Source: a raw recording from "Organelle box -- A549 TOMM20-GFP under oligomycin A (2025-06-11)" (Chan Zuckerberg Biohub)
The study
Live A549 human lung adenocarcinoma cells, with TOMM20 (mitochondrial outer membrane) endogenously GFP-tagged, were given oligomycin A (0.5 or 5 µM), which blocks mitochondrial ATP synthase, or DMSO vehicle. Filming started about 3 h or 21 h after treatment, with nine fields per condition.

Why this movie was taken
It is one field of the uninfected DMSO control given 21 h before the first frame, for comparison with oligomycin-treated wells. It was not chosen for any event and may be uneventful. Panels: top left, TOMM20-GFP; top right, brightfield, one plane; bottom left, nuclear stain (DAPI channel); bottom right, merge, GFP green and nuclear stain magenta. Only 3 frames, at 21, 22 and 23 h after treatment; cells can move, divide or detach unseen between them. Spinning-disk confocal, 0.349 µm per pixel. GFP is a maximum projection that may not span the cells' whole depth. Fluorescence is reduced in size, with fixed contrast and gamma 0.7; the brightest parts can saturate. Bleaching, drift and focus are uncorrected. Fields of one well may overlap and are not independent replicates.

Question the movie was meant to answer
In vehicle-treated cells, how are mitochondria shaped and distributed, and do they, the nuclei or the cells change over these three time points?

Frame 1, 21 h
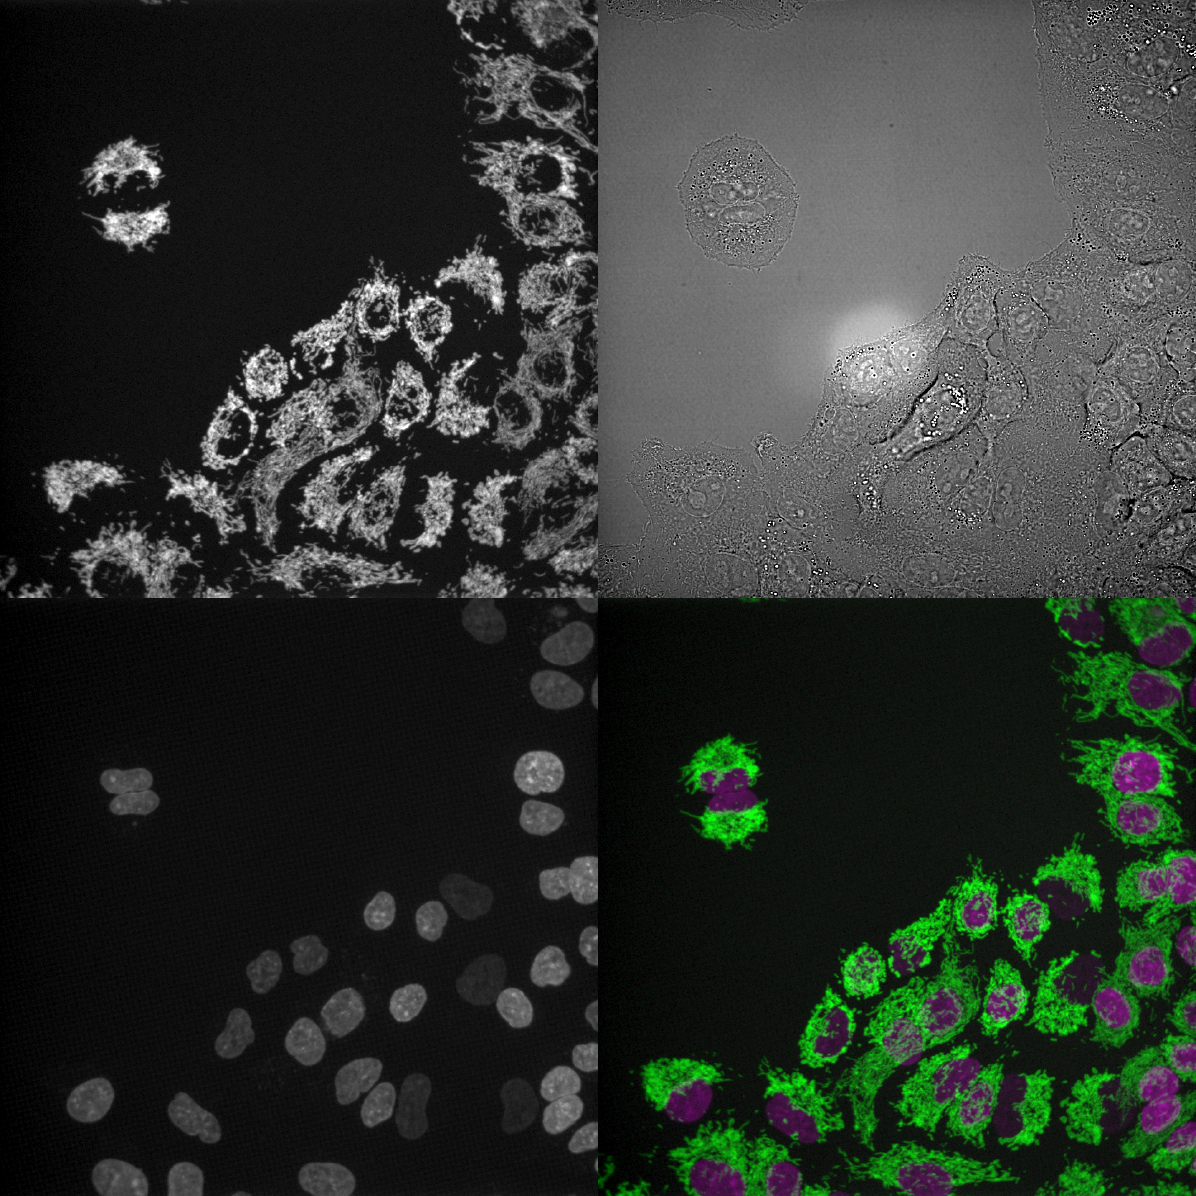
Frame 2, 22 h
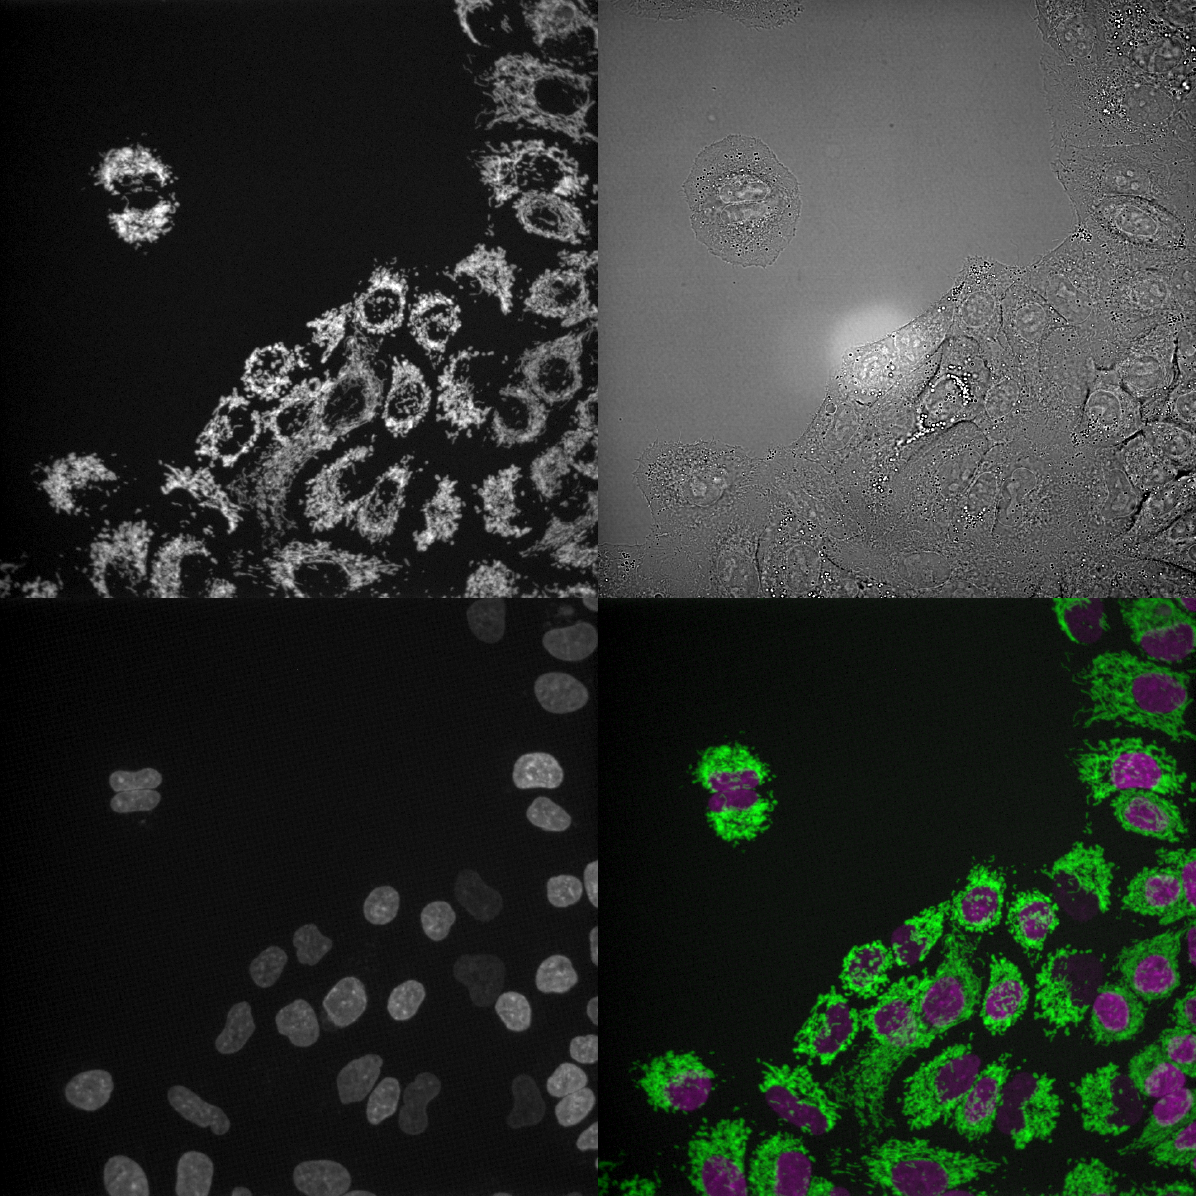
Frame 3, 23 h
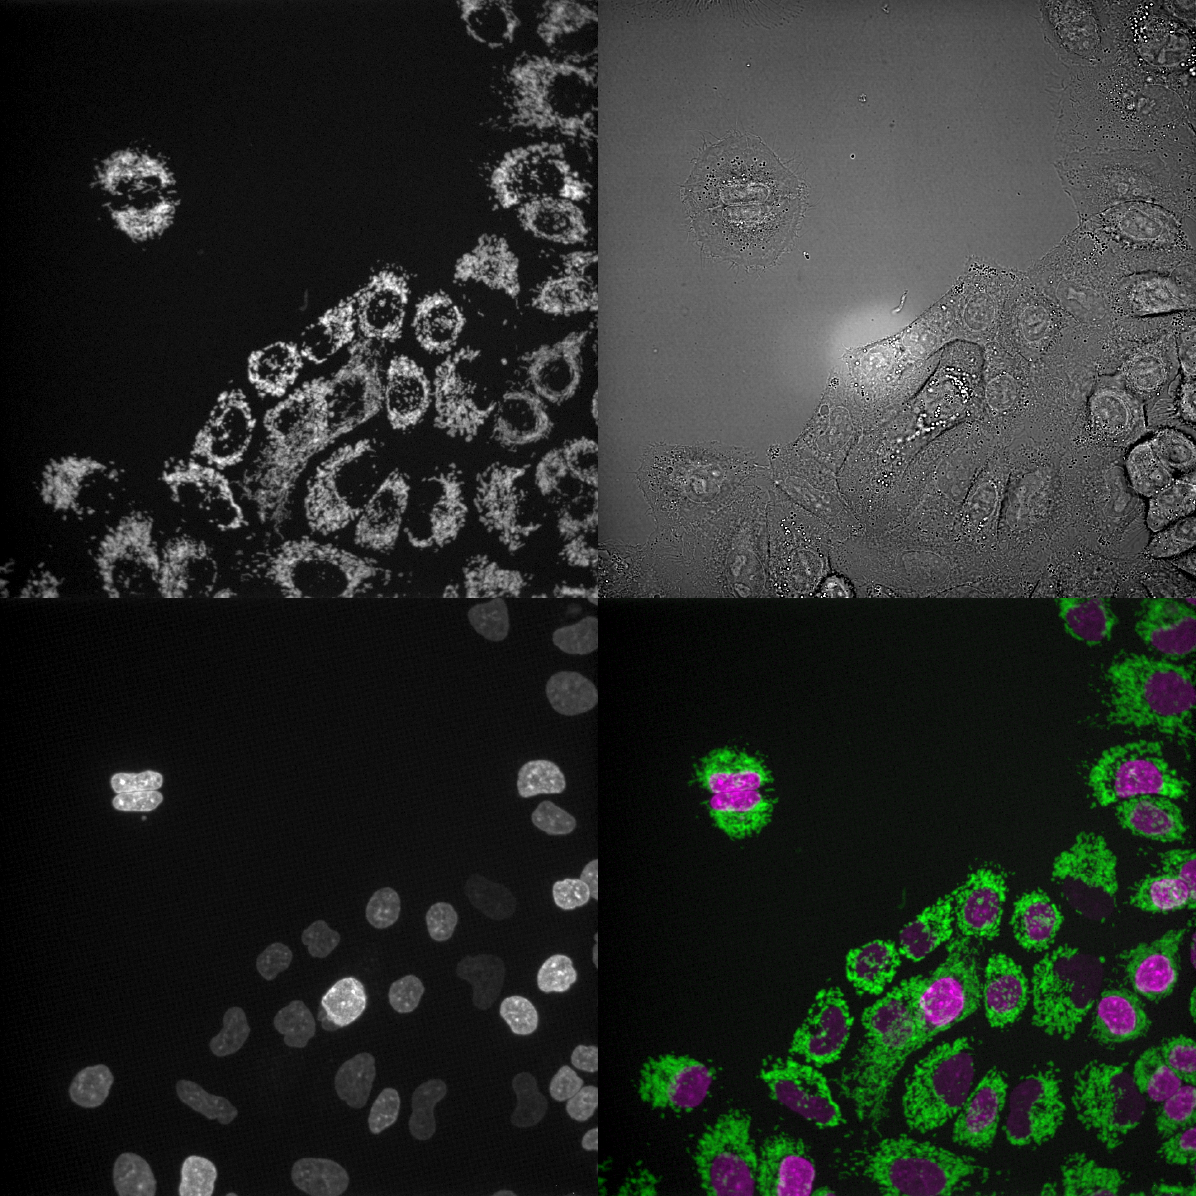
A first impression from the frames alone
Mitochondria shorten and withdraw over two hours without any ATP synthase inhibitor. At 21 h several cells send long TOMM20-GFP filaments into the thin lamella. By 23 h the same cells hold mostly dots and short rods nearer the nucleus, while the sheet edge barely moves. The vehicle baseline is therefore drifting in the same direction as the expected oligomycin effect. Fission exceeding fusion plus weaker outward transport would explain it. Light, dye or stage stress is a guess at the cause, and focus change or bleaching could exaggerate it by hiding thin peripheral tubules.

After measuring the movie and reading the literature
Untreated cells' mitochondria shorten during two hours of filming
In drug-free control cells, long thread-like mitochondria give way to shorter, dot-like ones nearer the nucleus within two hours of the first image, whether vehicle was added 3 or 21 hours earlier, so something about the filming session rather than time since treatment is the likely, but untested, cause.

The cause could not be tested: no field was filmed only once, and the one available check of dye-dependent light damage, more fragmentation in brighter-stained cells, failed. The shape change itself is seen.

In the raw frames, cells at the upper free edge and the island begin with long curved filaments and end with dots and short rods. A local shape score, 0 for a line and 1 for a dot, rose from 0.404 to 0.433 to 0.447. It rose in 17 of 20 tracked cells here and in 52 of 62 over three DMSO movies. The rise is clearest 5-10 um from the nucleus (0.408 to 0.471) and slight beside it. Length in micrometres was not measured, and a skeleton measure was flat.

Could projection or display have produced it? Dimming could not (0.406; 17 of 34 cells). Blur reaching 0.428 widens mitochondria by about 40%, while real width was constant and nuclear rims stayed sharp in this movie and in DMSO 3 h. But mild blur alone makes 17 of 23 DMSO 3 h cells score higher, by about half the real rise, and rims softened at frame 3 in the other four movies. The maximum projection may omit basal planes, so some of the inward shift could be lost periphery.

Inward movement is uneven. GFP lay nearer the nucleus in 49 of 62 DMSO cells. In the topmost cell the gap to the cell edge grew from 14.7 to 22 um; in its neighbour it did not change, and the island compacted within a similar outline that had retraction fibres by frame 3. Contraction contributes.

The informative comparison is between wells. DMSO given 3 h before filming starts and ends where DMSO given 21 h before does (0.378 to 0.443, against 0.386-0.404 to 0.436-0.447). Change follows frame number. Four of five other movies clearly agree; 5 uM oligomycin at 3 h is already dot-like and does not (12 of 25 cells). Vehicle cells at frame 3 approach 5 uM cells at frame 1 (0.431, 0.471), so first frames are the safer comparison. With one or two fields per condition, no drug-effect size is claimed.

Light is my leading guess (50%); stage environment or dye toxicity would look the same. Fission and transport were not observed. The record does not mention this, and no source paper was found. Light turning thread-like mitochondria into dots is published (PMC6277708). What remains new is this case and its warning to users of the dataset.

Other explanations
1. Focus or loss of basal planes in the projection, about 15% as main cause. For: brightfield focus changes at frame 3; mild blur mimics part of the per-cell rise in DMSO 3 h (17 of 23 cells, +0.031); rim sharpness drops at frame 3 in four movies. Against: mitochondrial width constant in the main movie; rim sharpness steady in the main and DMSO 3 h movies; rise already present at frame 2. Loss of the thin basal periphery is not excluded and could produce part of the inward shift.
2. Bleaching hiding thin tubules, under 5%. Dimming reproduces neither dotness nor distance.
3. Time in culture or vehicle, under 5%. The 3 h and 21 h DMSO movies match.
4. Cell contraction, a likely contributor. For: retraction fibres; the second upper cell's mitochondria moved with its edge; nuclear area fell in tracked main-movie cells (1858 to 1519 px). Against as sole cause: topmost cell and island compact more than their outlines.
5. Stage environment or dye toxicity, about 35%, not separable from light.
6. Swelling or rounding without fission. Width is constant, so disfavoured, but resolution is too low to exclude it.

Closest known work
Nearest: PMC6277708 (passages opened). 450 nm light for 12 h turns thread-like mitochondria of R28 cells into dots; the inhibitor Mdivi-1 preserved length. Same: tubules to dots without drug. Differs: lamp exposure over hours, retinal cells, causal controls. Left as new: only the case, that is vehicle A549 TOMM20-GFP cells in a sparse confocal series, and its size relative to oligomycin in this dataset.

PMC11853634 (passages opened): laser exposure, including spinning disk, alters mitochondrial shape in dyed, fission-restricted fibroblasts. Differs: pearl-necklace shape, red dye dependence.

PMC8161535 (passages opened): illumination of dyed mitochondria causes swelling and rounding. Differs: super-resolution imaging, swelling not seen here.

PMC11567556 (passages opened): light dose changes mitochondrial and oxidative-stress gene expression in organoids; no mitochondrial shape passage found.

PMC8718804 and PMC12738901 (seen in a check, not opened): phototoxicity by motility and by mitotic timing or cell size. PMC5346411 (seen in a check, not opened): loss of membrane potential fragments the network.

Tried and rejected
Against my reading or uninformative: skeleton branch length flat in the main movie; oriented-line ratios fell in the main movie but not uniformly elsewhere, e.g. DMSO 3 h r15 0.522 to 0.526; stain correlation inconsistent; centre-edge gradient not consistent; dotness near the nucleus hardly changed in the main movie and fell back beyond 10 um at frame 3; frame-by-frame rises only 19 of 30 and 19 of 29 in the main movie, and 14 of 27 from frame 2 to 3 in DMSO 21 h same well; mild blur mimics part of the per-cell rise; rim sharpness fell in four movies; one upper cell showed no gap change.

Failed: front, gap and island-area figures of a check, redone in a check. Folders other3 and other4 were on disk but not opened by me; they entered only the registration in a check and are not counted. Total GFP was not used as a bleaching dose because it mixes in shrinkage and focus.

